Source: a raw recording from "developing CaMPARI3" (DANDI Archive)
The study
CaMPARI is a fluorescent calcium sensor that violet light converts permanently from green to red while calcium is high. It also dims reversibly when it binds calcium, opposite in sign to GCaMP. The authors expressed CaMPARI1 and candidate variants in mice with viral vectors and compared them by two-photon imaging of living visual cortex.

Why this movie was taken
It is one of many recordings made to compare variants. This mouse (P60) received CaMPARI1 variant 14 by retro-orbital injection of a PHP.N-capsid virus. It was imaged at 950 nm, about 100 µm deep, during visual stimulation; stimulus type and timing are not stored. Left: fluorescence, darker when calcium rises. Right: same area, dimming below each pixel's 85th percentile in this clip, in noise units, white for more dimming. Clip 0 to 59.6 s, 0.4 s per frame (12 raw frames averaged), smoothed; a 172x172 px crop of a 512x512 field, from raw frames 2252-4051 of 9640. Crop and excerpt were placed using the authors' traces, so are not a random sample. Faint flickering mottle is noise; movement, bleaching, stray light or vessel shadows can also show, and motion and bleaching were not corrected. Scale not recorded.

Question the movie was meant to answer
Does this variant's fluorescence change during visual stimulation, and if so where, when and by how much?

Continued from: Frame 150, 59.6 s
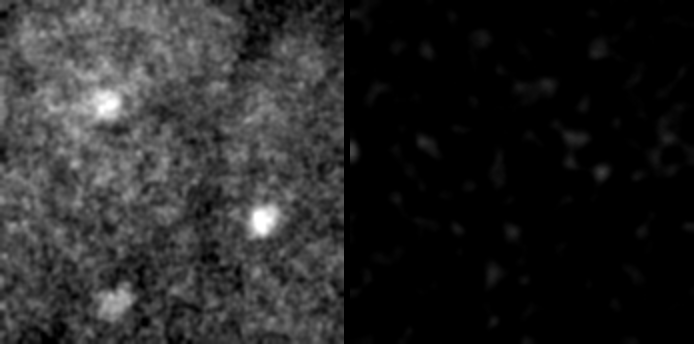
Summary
In resting neurons, CaMPARI is mostly calcium-free and bright. Spikes open calcium channels, calcium-loaded calmodulin wraps its target peptide and the unconverted sensor dims; pumps and exchangers then restore calcium and light. At 0.0 s three probable neuronal somata are bright in a neuropil haze. The lower soma starts to dim at about 6.4 s, roughly a second before the haze, and is 46% down (of its light above the haze) at 8.8 s; the upper soma is 32% down at 10.0 s. The haze is nearly back by 11.2 s, the upper soma only by about 14.4 s, and the lower one keeps a 20 to 26% loss until 17.2 s before returning quickly by 18.4 s. The upper cell dips again by about 23% near 18 s, by 16 to 25% from 25.6 to 29.6 s, clearing by 32.4 s, and by 24% near 48.4 s. At 34.8 s it loses 54%, its largest change, regaining half by 36.4 s and all by 39.6 s, after the neuropil has quieted. All three cells end bright. Calcium best explains the strong somatic episodes. The tissue stays within about 3% of a soma's width sideways, so lateral movement does not explain them, but changes in depth were not measured.

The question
The movie answers most of this. The fluorescence changes reversibly in two of three somata: both dim around 8 to 12 s (10.0 s frame), by 46% and 32% of their light above the haze, and the upper one loses 54% at 34 to 36 s (34.8 s frame). These sizes are relative to the local haze, so they are not the fractional change of the sensor itself. The second strong episode is the better evidence for calcium, because the loss outlasts the haze dimming and no other soma has a loss of comparable size, although the other two dip by 14 to 21% with the haze. In quiet stretches the somata stay within about 12% of their own level. Haze and somata at 59.6 s are at least as bright as at the start, which argues against bleaching. Neuropil dimming, as at 27.6 s, is weak and cannot be separated from focus or brightness changes, though at 8 to 10 s the soma across the dark band keeps nearly all its light, which argues against a drop in illumination. Without stimulus times, a visual origin cannot be established.

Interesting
1. The lower soma leads the haze in the first strong episode and, weakly, before the second, whereas the upper soma trails the haze in recovery. They may share some input while differing in tuning or excitability. Confidence is moderate that their signals differ, low on the cause. Repeated trials with known stimuli and neuropil subtraction would test this.

2. The soma across the dark band never shows a large response; it loses at most about 14%, mostly on one side and with the haze bouts. It could be untuned or silent, carry enough sensor to buffer calcium, or not be a healthy neuron. Confidence is high that it has no large response, low for any explanation. Whole-cell recording with evoked spikes, plus cell-type labelling, would distinguish these.

3. The haze returns halfway from several of its dips in about a second, whereas purified CaMPARI1 releases calcium with a half-time near 2.4 s (PMC6202339). Either variant 14 in warm tissue is faster, or part of the haze signal is not calcium. Visually driven neuropil in mouse cortex is known to be coherent over at least 200 µm (PMC5519560), so widespread dimming alone does not decide it. Confidence is low. A calcium-insensitive second marker, fast volume imaging and tracking of running and pupil size would separate activity from focus changes.

